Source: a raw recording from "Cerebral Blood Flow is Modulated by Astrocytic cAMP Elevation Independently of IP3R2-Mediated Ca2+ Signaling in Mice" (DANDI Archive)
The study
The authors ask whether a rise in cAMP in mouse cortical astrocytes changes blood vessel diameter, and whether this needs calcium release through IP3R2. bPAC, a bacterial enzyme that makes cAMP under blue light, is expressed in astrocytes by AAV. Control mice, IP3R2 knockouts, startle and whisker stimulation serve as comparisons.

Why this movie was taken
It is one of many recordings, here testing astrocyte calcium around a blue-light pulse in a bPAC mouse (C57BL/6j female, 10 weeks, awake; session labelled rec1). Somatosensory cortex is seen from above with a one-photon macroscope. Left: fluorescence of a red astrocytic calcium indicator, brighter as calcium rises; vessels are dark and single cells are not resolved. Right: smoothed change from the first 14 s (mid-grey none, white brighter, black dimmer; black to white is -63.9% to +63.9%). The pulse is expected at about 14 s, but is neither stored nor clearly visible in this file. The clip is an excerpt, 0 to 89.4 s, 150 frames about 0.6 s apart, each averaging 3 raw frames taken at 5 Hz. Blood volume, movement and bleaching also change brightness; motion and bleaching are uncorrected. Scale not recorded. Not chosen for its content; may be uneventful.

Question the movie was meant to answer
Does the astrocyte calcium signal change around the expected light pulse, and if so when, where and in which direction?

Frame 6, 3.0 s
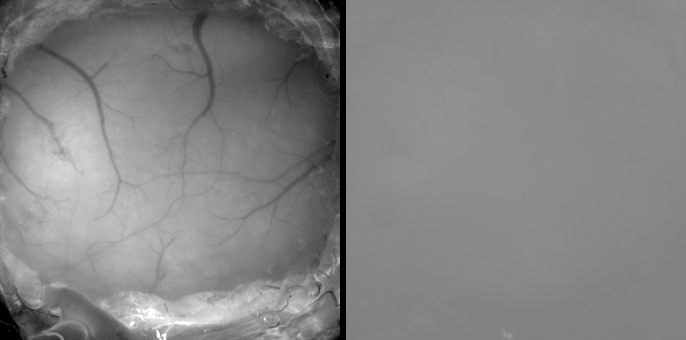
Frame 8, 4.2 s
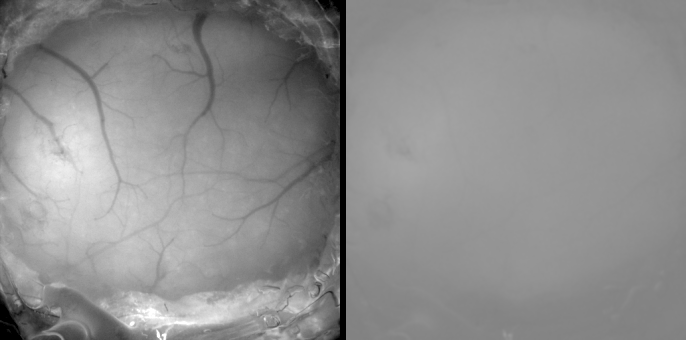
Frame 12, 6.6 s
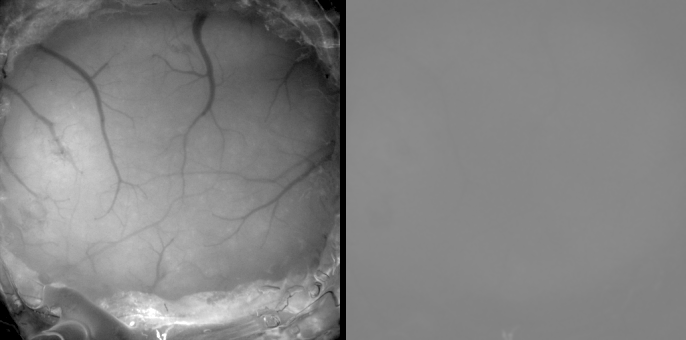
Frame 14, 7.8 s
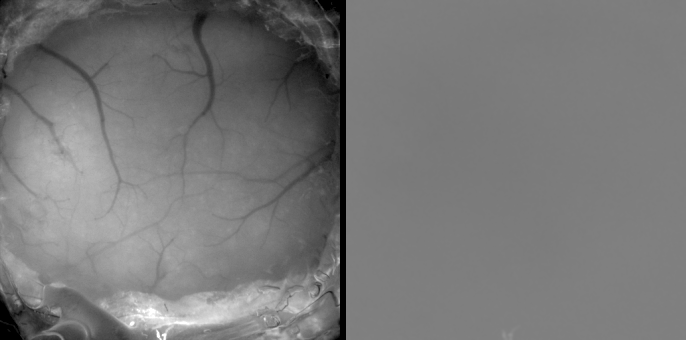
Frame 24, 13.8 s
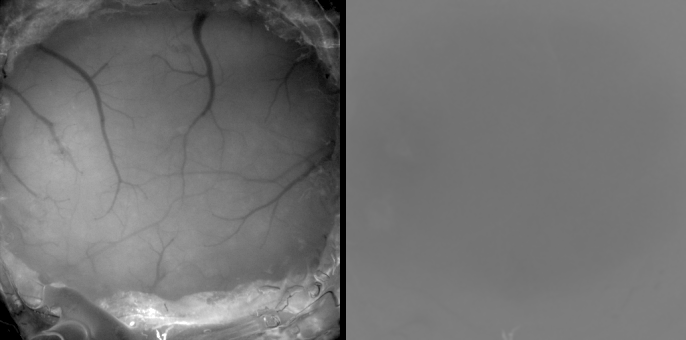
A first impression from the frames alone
The spatial bias of the small spontaneous rises appears to invert after the light response. Frames and measured notes: before the pulse, the spontaneous rise is largest on the bright side (about 17% versus 13% in the centre). After it, the rises near 28, 49 and 76 s are largest on the dim side; at 28 and 49 s the bright side gains least. The bright side also gave the largest light response. Inference: astrocytes most strongly driven by the light may be partly refractory to a later shared input, through depleted stores, desensitised receptors or IP3R2, or cAMP acting on Gq signalling. If so, one pulse reshapes how the network hears arousal for up to about a minute. Caveats: there is only one pre-pulse event, the bright side starts from a raised tail, and blood or rim brightness contributes to the later rises.

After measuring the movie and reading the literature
Later brain-cell calcium surges favour the opposite side
In one mouse, three of five sizeable calcium-indicator surges after a blue-light pulse were strongest on the opposite side of the window from the single surge seen before it, but this looks more like surges differing from one to the next than like the most light-driven side becoming exhausted, which could not be ruled out.

What is missing comes first: there is only one rise before the pulse, no behaviour, no haemodynamic correction and no knockout movie, so the proposed cause cannot be tested here.

Astrocytes in awake cortex show large shared calcium rises, usually linked to arousal or movement. The first reader saw that the rise before the light pulse was strongest on the bright left side and three later ones on the dim right, and proposed that the most light-driven astrocytes had become refractory.

The contrast is in the pixels. The left/right ratio falls from 1.42 to 0.37, 0.37 and 0.49 at 28, 49 and 76 s, also in the unsmoothed panel. Clipping, camera offset and sideways motion do not explain it. But it covers 3 of 5 sizeable later rises: 60 s is near even (0.87) and 86 s is back to left-weighted (1.11). With broader regions and the tail subtracted the shift is smaller. The excerpt itself, with 14 s before the pulse, limits the 'before' to one rise.

The three inverted rises share nearly one footprint (r 0.99), and vessels brighten in them. In the same mouse's other recording that footprint returns once in nine later rises, 64 s after the pulse (r 0.92), whereas six of nine resemble the left-weighted map, starting 18 s after the pulse. Early loss followed by recovery predicts the reverse order. The simplest reading, which is inference, is that rises differ in footprint and chance chose the order. It is not tidy: two footprints fail to describe 60 and 86 s, and the lag at the right side does not separate the types.

Refractoriness keeps some support. The bright side gained less in 5 of 5 later rises (4-7% against 18.6%), even from a recovered baseline, and lost gain still follows light response after position is removed (-0.19 to -0.50; -0.12 to -0.56 in another mouse). But tiles are not independent, light and position are almost the same variable (-0.89), and the same mouse's other recording shows no consistent sign (-0.33 to +0.41). Ratios climb with time in one of four bPAC recordings and also in both controls, which had no driven response; on the other side, none of nine large control rises inverts. Blood or focus change may contribute to the vessel-brightening rises.

Reduced astrocyte responses soon after a strong one are already published (PMC10278990), as is the effect of resting calcium on amplitude (PMC7068654). The source paper could not be retrieved. Several rises before each pulse, with behaviour and haemodynamic correction, would decide. A modest lead, in one mouse.

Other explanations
1. Refractoriness where the light response was strongest, about 20% as main cause. For: loss of gain follows light response (rho -0.76 to -0.91 over all six post-pulse rises); adding both left-right and up-down position leaves partials of -0.48, -0.31, -0.34, -0.19, -0.22, -0.50 (28, 38, 49, 60, 76, 86 s), little changed on unclipped tiles; another bPAC mouse (rec_16130128) gives -0.56, -0.50, -0.12. rec_16130120 shows ratios rising with time (rho 0.63, p 0.04). The bright side still gains less at 76 and 86 s, from baselines of 0 and -6%. Against: light response and left-right position correlate at -0.89 and neighbouring tiles are not independent, so these partials have no valid p value; the same mouse's other recording gives partials from -0.33 to +0.41 with no consistent sign. Ratios do not rise reliably with time in the other three bPAC recordings (rho 0.29, 0.15, -0.19), and they rise in both controls, which have no driven response (0.82, 1.0; n=7, 4). The upper strip responded more than the centre yet kept more gain in 4 of 5 rises (0.65, 0.79, 0.54, 0.74 against 0.42, 0.42, 0.46, 0.51), but less at 86 s (0.39 against 0.50), and its left half hardly differs from the centre.
2. Raised starting level or tail: contributes at 28 and 49 s (B starts at 16.0 and 8.6%); fails at 76 s (0.2%).
3. Blood, vessel or focus change, about 15% as main cause. For: vessels brighten in the 3 inverted rises. Against (inference): the excess at D (about 7-8%) exceeds the 1-2% vessel excess. Uncorrected, so not excluded.
4. In-plane motion: shifts up to 0.24 px times a gradient of 0.25% per px is <0.1%. Tilt or focus is not excluded.

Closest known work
Nearest: PMC10278990 (opened): somatosensory cortex of awake mice; the astrocyte response to a second run within 30 s is significantly diminished, attributed to store depletion and IP3R inactivation. Same: reduced response after a strong one. Differs: first event is locomotion rather than a bPAC pulse, and no side-to-side change is reported in the passages read. PMC7068654 (opened): higher resting calcium gives smaller transients; could cover 28 and 49 s, not 76 s. PMC7710743 (opened): mentions a refractory period of locomotion-driven cerebellar astroglia. PMC12440239 (opened): long-duty ChR2 stimulation lowers later astrocyte responses in slices. PMC10089924 (opened): arousal-linked astrocyte calcium. Left as new, if real: one cAMP pulse redistributing later spontaneous rises across cortex; not shown here.

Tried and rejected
Camera offset: scales all ratios alike. Clipping: light response only; repeated on unclipped tiles. Rigid motion: too small. Raised baseline alone: fails at 76 s. Vessel width: no event-locked change beyond noise. Temporal lag as a marker of event type: dropped, since 60 and 86 s also lag slightly. Two-footprint model: narrowed to one recurring footprint. Small right-weighted control rise at 45 s: not used, tile values in a differently windowed check were negative. Processing: averaging 3 frames (0.6 s) cannot make differences lasting seconds, and the unsmoothed panel agrees; the excerpt can create the before/after impression, because it starts at raw frame 255 of 1600 and leaves 14 s and one rise before the pulse. Scripts failing on syntax were rerun.

